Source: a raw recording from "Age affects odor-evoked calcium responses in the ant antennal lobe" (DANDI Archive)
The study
The authors image odour-evoked calcium in the antennal lobe of living clonal raider ants (Ooceraea biroi, line B; ie1-DsRed, ObirOrco-QF2, 15xQUAS-GCaMP6s) about two weeks or two months old, using five general odorants, two alarm pheromones or paraffin oil solvent, to ask whether odour coding differs with age.

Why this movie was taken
It is one trial of many, not chosen for what it shows. A 60-day-old worker receives 48% (v/v in paraffin oil) 4-methyl-3-heptanone, an alarm pheromone, triggered from 2.4 to 7.4 s. GCaMP6s reports calcium in Orco-positive olfactory sensory axons in the glomeruli. Two-photon, right lobe; up lateral, right anterior (the picture may be rotated or mirrored). Top: mean of 4 planes, 25-70 µm deep; bottom: 85-130 µm. Left: fluorescence, contrast set per row; right: dF/F against the first 3 volumes (dark grey none, brighter a rise, black a fall). 40 volumes, 1.21 s apart, 0-47.18 s; 0.385 µm per pixel. Only 8 of 33 planes are used, so some glomeruli are missed. Planes are aligned in x and y only: depth shifts can cause flicker or bright and dark mottling, and bleaching slow dimming.

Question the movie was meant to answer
Does calcium in the sensory axons change around the odour period and, if so, where, when and for how long?

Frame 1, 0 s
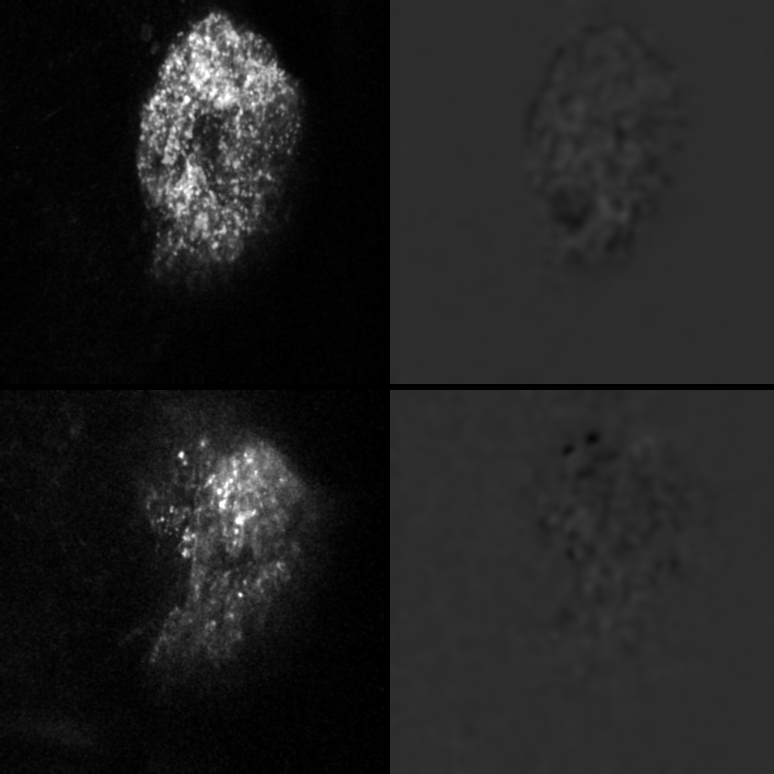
The right antennal lobe is at rest before the odour, and its sensory axons show no organised calcium change. Orco-positive olfactory neurons in the antenna send axons into this lobe. In insects generally, axons sharing a receptor converge on the same glomerulus, where they drive projection neurons and local interneurons. When an odorant opens the receptor-Orco channels, spikes reach the axon terminals and calcium enters through voltage-gated channels, so GCaMP6s here reports the input to the lobe rather than its output.

Resting GCaMP6s already outlines the anatomy. In the shallower slab, the axons form a dense, granular neuropil around a dim core, which probably holds few Orco-positive terminals and more unlabelled neurites. The deeper slab is dimmer, with streaks that may be axon bundles and scattered bright puncta, perhaps varicosities.

The dF/F is nearly flat at both depths, partly by construction because this volume belongs to its own baseline. Two small dips at the deep lateral edge are too isolated to suggest glomerular inhibition; slight depth shifts across bright puncta are likelier.

The alarm pheromone, triggered at 2.4 s, will test whether this older worker's axons respond, in which glomeruli and for how long.

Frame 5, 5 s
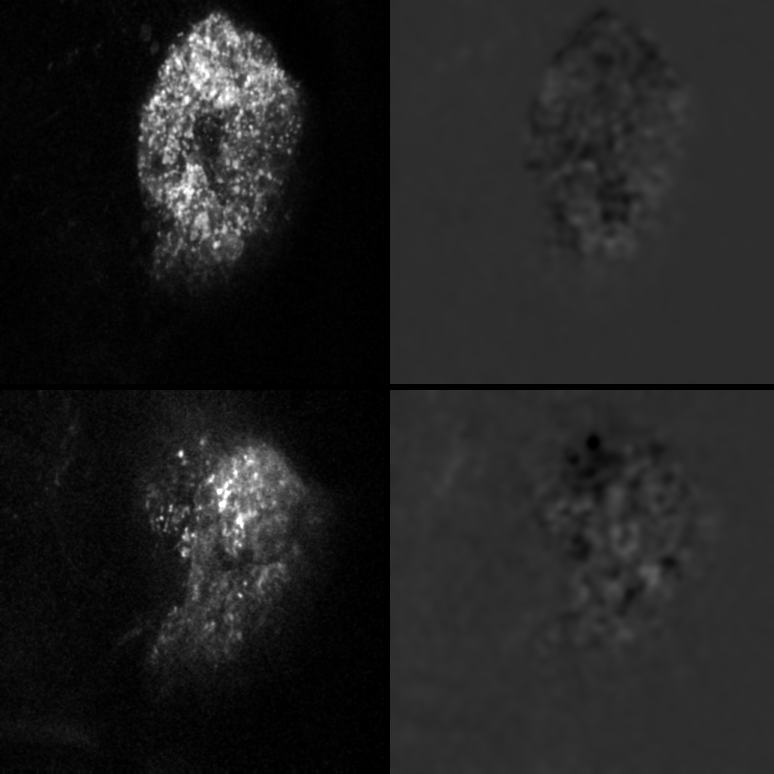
About 2.4 s into the odour command, one small group of sensory axons may be starting to respond. A receptor-matched input should lift a whole glomerulus in one compact patch and hold it there while odour persists. At the anterior edge of the deep slab, a small rise has climbed over two successive volumes to about 13%, more than almost any other site, and raw fluorescence there has crept up too. It lies beside a fall, so displacement is not excluded, but a steady climb after the trigger makes it the best candidate for an onset.

The rest of the lobe shows no convincing input. The shallow slab carries fine mixed rises and falls much like those at 1 s, before the odour. The deep lateral puncta darken at 1 s, brighten at 2 s and are dark again at 5 s. That brightening coincides with the trigger, but it is brief and the volume belongs to the baseline, so tissue moving in depth explains it better than spiking. A faint strand outside the lobe also comes into view at 5 s, supporting such movement.

Earlier work in this ant found that alarm pheromones activate only a few glomeruli, so a single site would not be surprising; other responders may lie between these planes.

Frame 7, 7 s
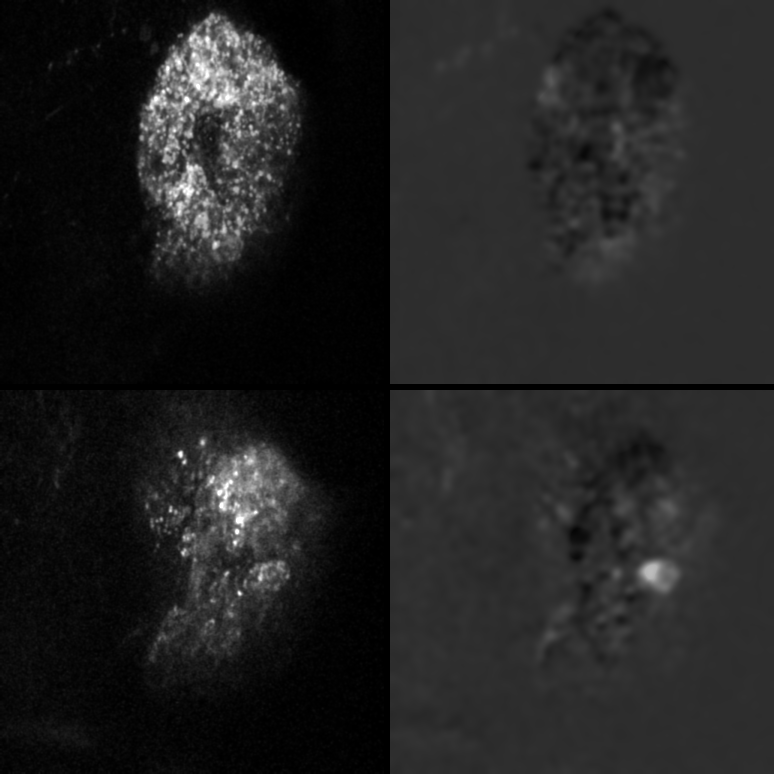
One glomerulus at the anterior edge of the deep slab is now responding. By 6 s calcium has risen by about 40% across a compact, rounded territory some 10 µm wide; at 7 s, with the odour command still on, it reaches about 55%, and the oval stands out in raw fluorescence. Depth movement would hardly fill one glomerulus-shaped patch and hold it there, so axons sharing a receptor tuned to 4-methyl-3-heptanone are probably firing and loading their terminals with calcium.

The small anterior rise at 5 s sits within this patch, so it was probably the onset. The delay after the trigger probably reflects odour travel plus GCaMP6s rise time. The posterior half is brighter, perhaps from uneven recruitment or resting fluorescence, or a second adjoining glomerulus.

Two weaker changes begin in the same volumes. A faint rise lateral to the responder, near the anterior margin, reaches nearly 20% and could be a second, weaker input. In the shallow slab a smooth, rounded anterolateral patch starts to dim, by about 9% at 7 s, while the rest of that slab is unchanged; its axons may be losing resting calcium. The faint strand at the deep posteromedial edge and the darkened puncta are more likely displaced structures. The strong excitatory input is thus confined to one sampled glomerulus.

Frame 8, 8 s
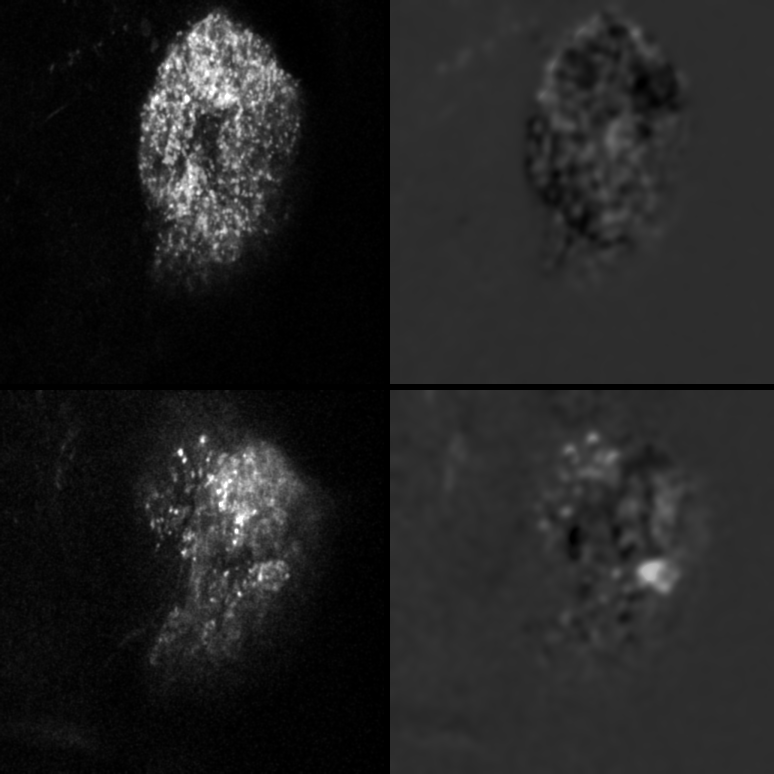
The responding glomerulus is still gaining calcium about 1 s after the odour command ended. The bright territory stays in the same place at the anterior edge of the deep slab and its mean rise grows from about 56% at 7 s to 65%, with the posterior part stronger and the anterior part still weaker. Odour may be lingering at the antenna or the axons may still be firing; the indicator's slow rise could add a little. The uneven rise persists, which keeps two adjoining glomeruli, or unequal recruitment within one, as possibilities.

The rounded anterolateral fall in the shallow slab deepens to about 14%, although the rest of that slab has not dimmed. Mottling now overlies it, but a patch that grows over three volumes in one place is more than reshuffled mottling, so these axons may be inhibited.

The faint rise lateral to the responder has strengthened for three volumes, to just over 20%, and is a candidate for weak second input. Farther posterior, several separate puncta brighten together beside a darker patch. They match the resting bright spots and fill no glomerulus, so a depth shift explains them better.

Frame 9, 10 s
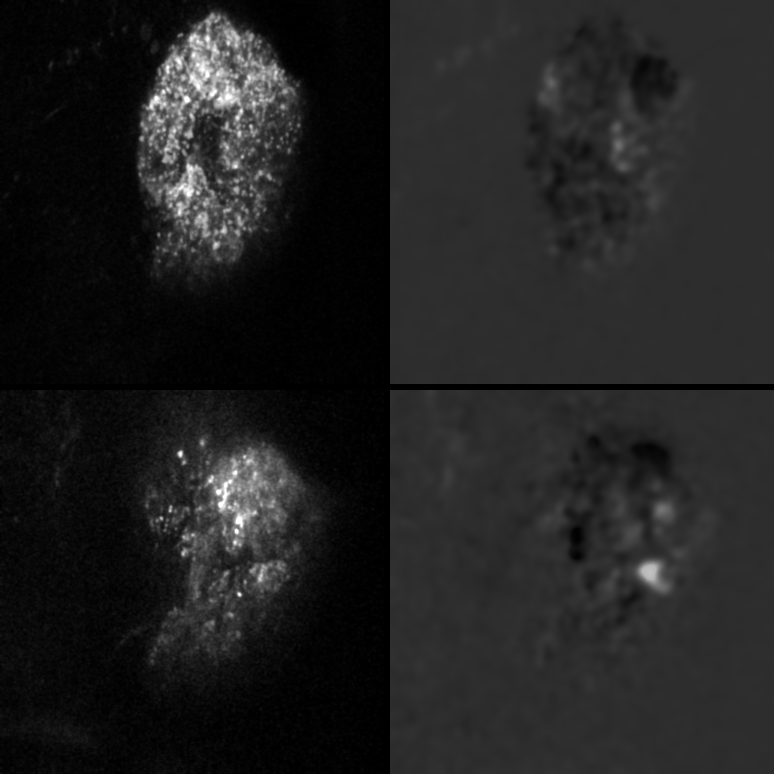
The responding glomerulus keeps its calcium mainly in the posterior part. About 2.5 s after the odour command ended, that part still carries a rise of more than 70% with a thin medial extension, while a notch has opened on the anterior side, where the rise is roughly halved but not abolished. The lateral puncta that brightened at 8 s darken in this same volume, so the lobe has moved in depth, and the notch probably reflects which part of the glomerulus lies in the planes rather than faster clearance there.

The rise lateral to the responder has condensed into a small rounded spot of similar strength to that at 8 s. It survives the reversal of the puncta, which keeps weak second input plausible.

A rounded anterolateral patch in the shallow slab, about 16 µm across, is now sharply defined, and a similar fall deepens near that position in the deep slab. The shallow mottling has eased, the rest of the slab is almost unchanged, and the patch is still about 13% down. These axons are therefore probably losing resting calcium, through receptor inhibition or presynaptic inhibition, as known in flies (PMC6416470). Another recording of this ant with the same odour shows a fall of the same shape in the same place, which makes chance displacement unlikely.

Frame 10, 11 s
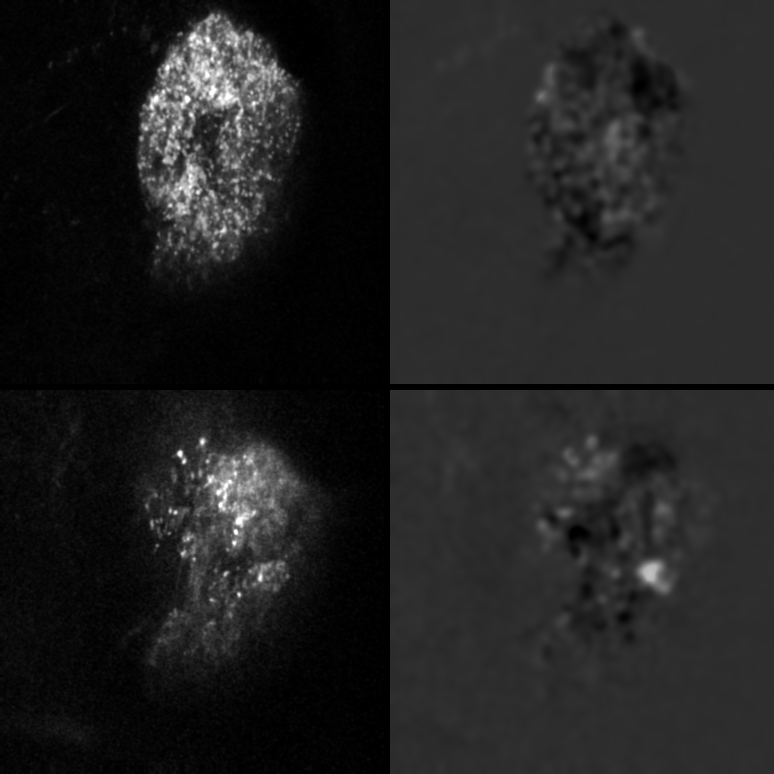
The responding glomerulus still holds its calcium about 4 s after the odour command ended, so its axons are either still being driven by lingering pheromone or clearing calcium slowly. The mean rise, about 56%, is the same as at 10 s; the posterior part is slightly broader and the medial extension persists. The notched anterior part is no lower, so nothing here suggests that it is recovering faster.

Most other changes reverse too quickly to be input. The posterolateral puncta of the deep slab, dark at 10 s, are bright again, while the medial end of the shallow slab darkens in patches; both fit the lobe shifting in depth. The spot lateral to the responder weakens to about 15% as they do, so movement affects it too, but it does not vanish.

The anterolateral fall behaves differently. It remains at both depths, and in the shallow slab it is as deep as at 10 s although the puncta have reversed twice in three volumes. Its edges are more mottled, but a fall that ignores the direction of movement is better explained by inhibition than by displacement.

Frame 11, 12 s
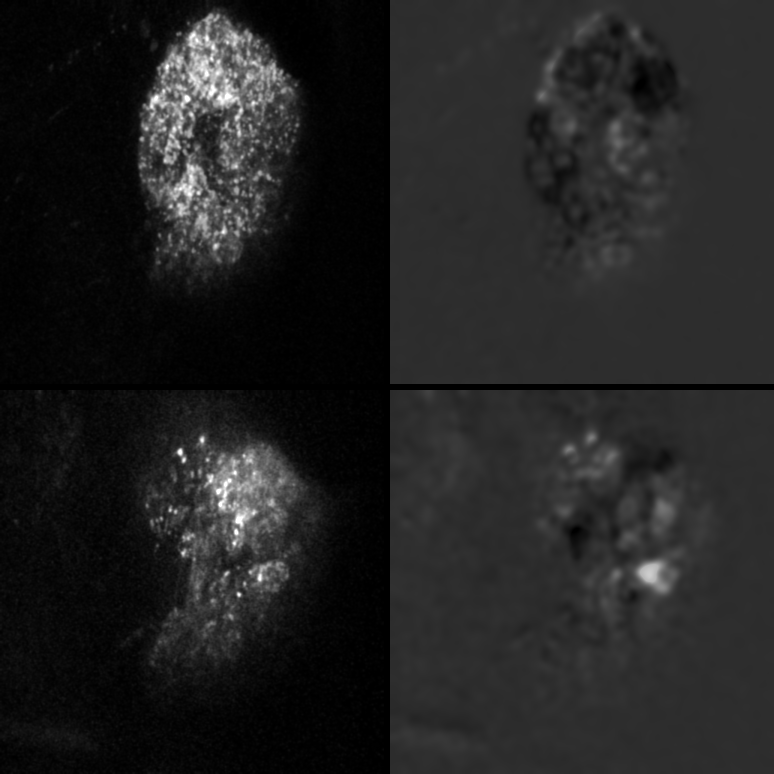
The responding glomerulus is gaining calcium again almost 5 s after the odour command ended. Its mean rise climbs from about 56% at 11 s to just over 70%, above its level at 8 s, with a stronger posterior part and a rim of signal curling around a dimmer anterior core. The posterolateral puncta are about as bright as at 8 s, so a depth shift does not readily account for the gain. GCaMP6s decay alone should have begun to dim it by now, so lingering pheromone or persistent firing probably still drives these axons. In flies, intense odour pulses likewise leave olfactory neurons firing after the pulse (PMC4994068).

Lateral to it, the weak streak has become a smooth oval close to 30%, with two fainter patches just posterior. Its rounded outline and its presence since 6 s resemble a second, weaker glomerular input. However, the faint strand outside the lobe has reappeared at the posteromedial edge, and in the shallow slab the medial patches have recovered while the posterior margin has darkened, so some displacement continues.

The anterolateral fall has deepened to about 17% in the shallow slab while the rest of that slab is unchanged. It has shrunk in the deep one, where movement blurs it, but the shallow axons still look inhibited.

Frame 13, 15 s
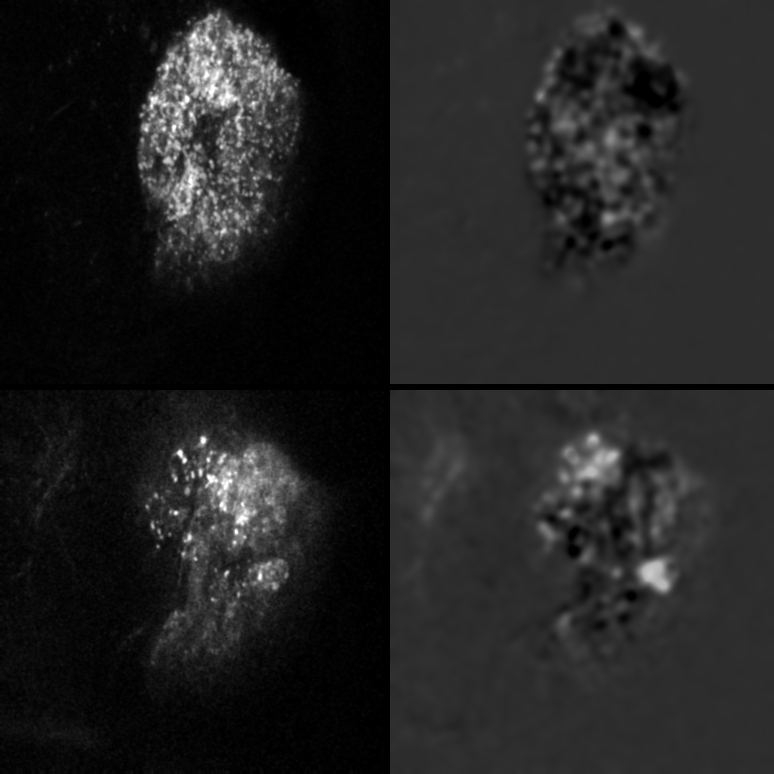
The responding glomerulus reaches its highest calcium so far, a mean rise of nearly 80%, about 7 s after the odour command ended. The strong core is about as intense as at 12 s, but the rise is now more even and reaches further medially and anteriorly. The mean was already above 70% at 13 s, when the lobe had moved little, so lingering pheromone or prolonged firing probably still drives these axons, and the shift at 15 s adds the filling. This makes uneven filling look increasingly like a matter of depth, which weakens the case for two adjoining glomeruli.

The rest of the lobe has mostly shifted rather than responded. Between 13 and 15 s, sharp mottling spreads through both slabs, the posterolateral puncta brighten as a cluster, and faint fibres outside the lobe, visible since 13 s, remain in view. The main oval lateral to the responder is still strong at 13 s and is drawn into a streak by 15 s, but keeps a rise of over 20%; only the fainter patches beside it disappear. A weak second input therefore remains plausible.

The anterolateral fall persists at both depths and reaches about 19% in the shallow slab. Mottling now roughens it, but it was equally rounded in the quieter volume at 13 s, and the rest of the slab has not dimmed, so inhibition still fits best.

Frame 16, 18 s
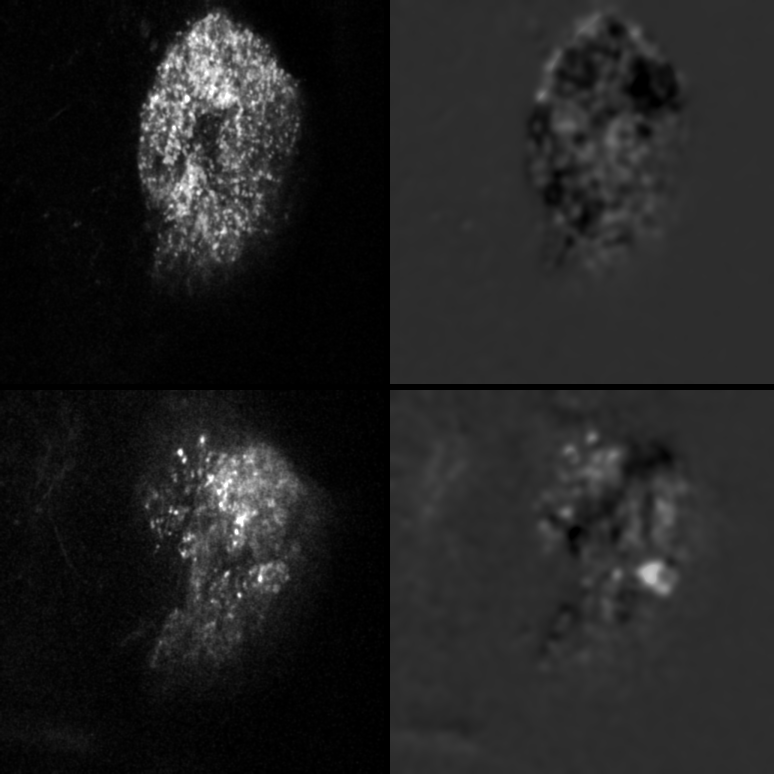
The responding glomerulus still holds high calcium almost 11 s after the odour command ended, though its mean rise has eased from nearly 80% at 15 s to about 65%. Its posterior part stays strong, but a rim again encloses a dimmer anterior core, much as at 12 s. Part of this easing is depth, because the core filled and hollowed as the lobe moved, but the first slow loss of calcium may be included. So long a rise outlasts GCaMP6s decay, which leaves lingering pheromone or prolonged firing likelier. In honeybees, sensory axon branches lie mainly in the outer region of a glomerulus (PMC4148592), so a hollow section is plausible here, though unproven.

The displacement is easing: the lateral puncta fade steadily from 16 to 18 s, and the medial end of the shallow slab recovers at 18 s. The anterolateral fall does not ease with it. It stays near 19% in the shallow slab and broadens in the deep one, while the rest of the shallow slab is almost at baseline, so neither movement nor bleaching explains it well, and inhibition is likelier.

The elongated rise lateral to the responder also persists, at about 25%, through the movement and its easing. It behaves more like a weak second input than like the displaced puncta.

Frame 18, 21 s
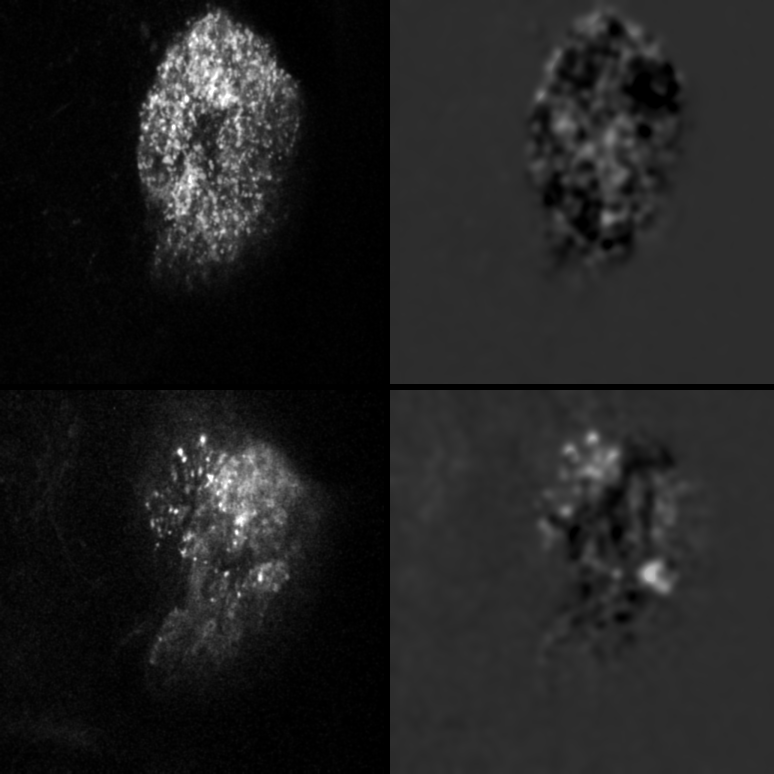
The responding glomerulus still holds calcium about 13 s after the odour command ended, but its axons seem to be starting to recover. Its signal is unchanged at 19 s, then drops to a mean rise of about 55% at 21 s, leaving a posterior crescent around a dimmer core that is still well above baseline. At 17 s, with the lateral puncta equally bright and so the lobe at a similar depth, the mean was nearly 70%. Waning pheromone drive with slow calcium clearance would produce this, although one such comparison cannot exclude a different direction of movement.

Displacement has resumed. The posterolateral puncta brighten again from 19 s, while dark patches spread through the medial part of the deep slab and the medial end of the shallow one.

The elongated rise lateral to the responder weakens over the same interval, from about 26 to 17%. It could be a weaker input recovering alongside the main one, or a structure moving out of the planes. The anterolateral fall stays near 20% in the shallow slab but thins to a narrow band in the deep one. Inhibition remains likely in the shallow axons, whereas the deep change follows the movement more closely.

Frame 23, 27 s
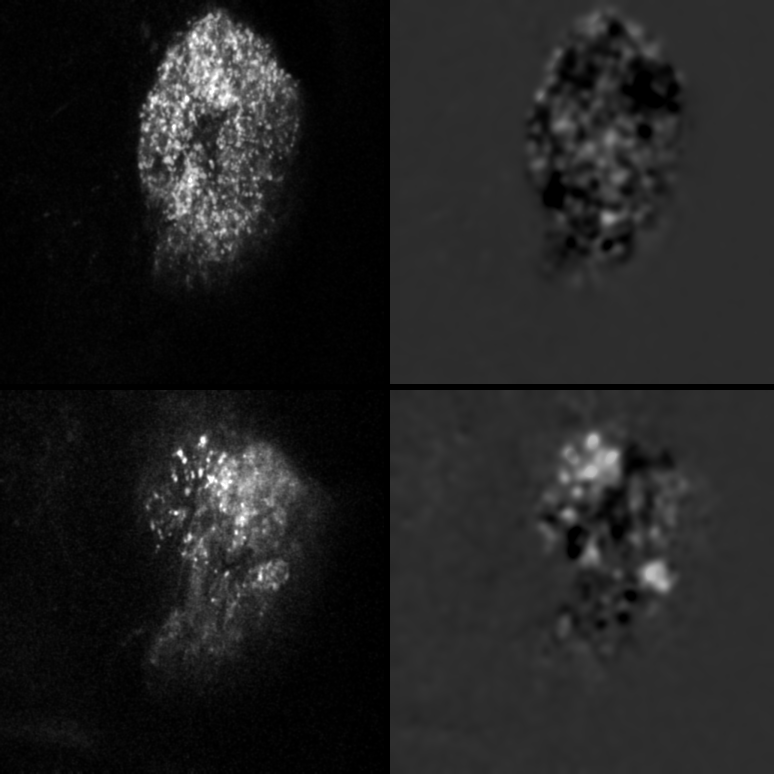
The responding glomerulus is slowly losing calcium about 19 s after the odour command ended, although it remains far above baseline. Its mean rise is now near 60%; at 15 s, when the posterolateral puncta were about equally bright and the patch equally filled, it was nearly 80%. The core fills at 22, 25 and 27 s, when those puncta are brightest, and hollows at 23 and 24 s, when they fade. This shared rhythm points to tissue moving in depth and hides the decline, whereas the posterior part persists throughout. A decline this slow greatly outlasts typical GCaMP6s decay, so pheromone lingering at the antenna or prolonged firing probably sustains the rise.

The shallow slab's mottling eases at 24 s, but the anterolateral fall does not ease with it: the patch stays about 20% down, against 3% for the rest of the slab. Neither displacement nor uniform bleaching explains such a local, steady fall, so sustained inhibition of these axons remains the better reading.

The rise lateral to the responder has thinned to faint streaks of about 15%. It is fading alongside the main response, as a weak second input would, but no longer has a glomerular outline.

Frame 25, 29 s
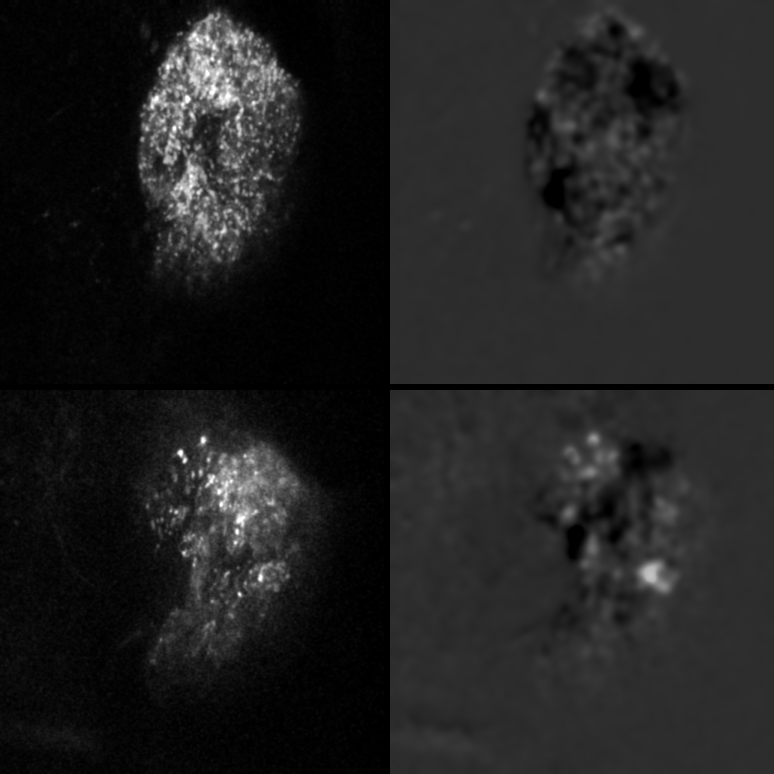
The responding glomerulus still holds its calcium about 22 s after the odour command ended, even as the lobe moves closer to its baseline position. Its mean rise is close to 60%, with a posterior core at least as bright as at 27 s, while an anterior notch reopens. The posterolateral puncta fade at 28 s and stay dim, and the dark spots medial to the responder clear by 29 s. This hollowing alongside fading puncta repeats the earlier rhythm, so it reflects depth rather than axons switching off. A strong core that survives the shift points to lingering pheromone or continued firing, though neither can be tested here; in a similar depth state at 18 s the mean was about 65%, so calcium is being lost only slowly.

The shallow slab's mottling largely clears at 29 s, yet the anterolateral fall remains, still near 20%. A smaller posteromedial fall has strengthened and weakened with the movement and probably includes residual drift. The anterolateral one has not followed it, which favours inhibition there.

Lateral to the responder, the streaks give way to a faint rounded patch of about 20%, in the same place as the oval at 12 s. Its return as the lobe settles supports a weak second input that movement had blurred.

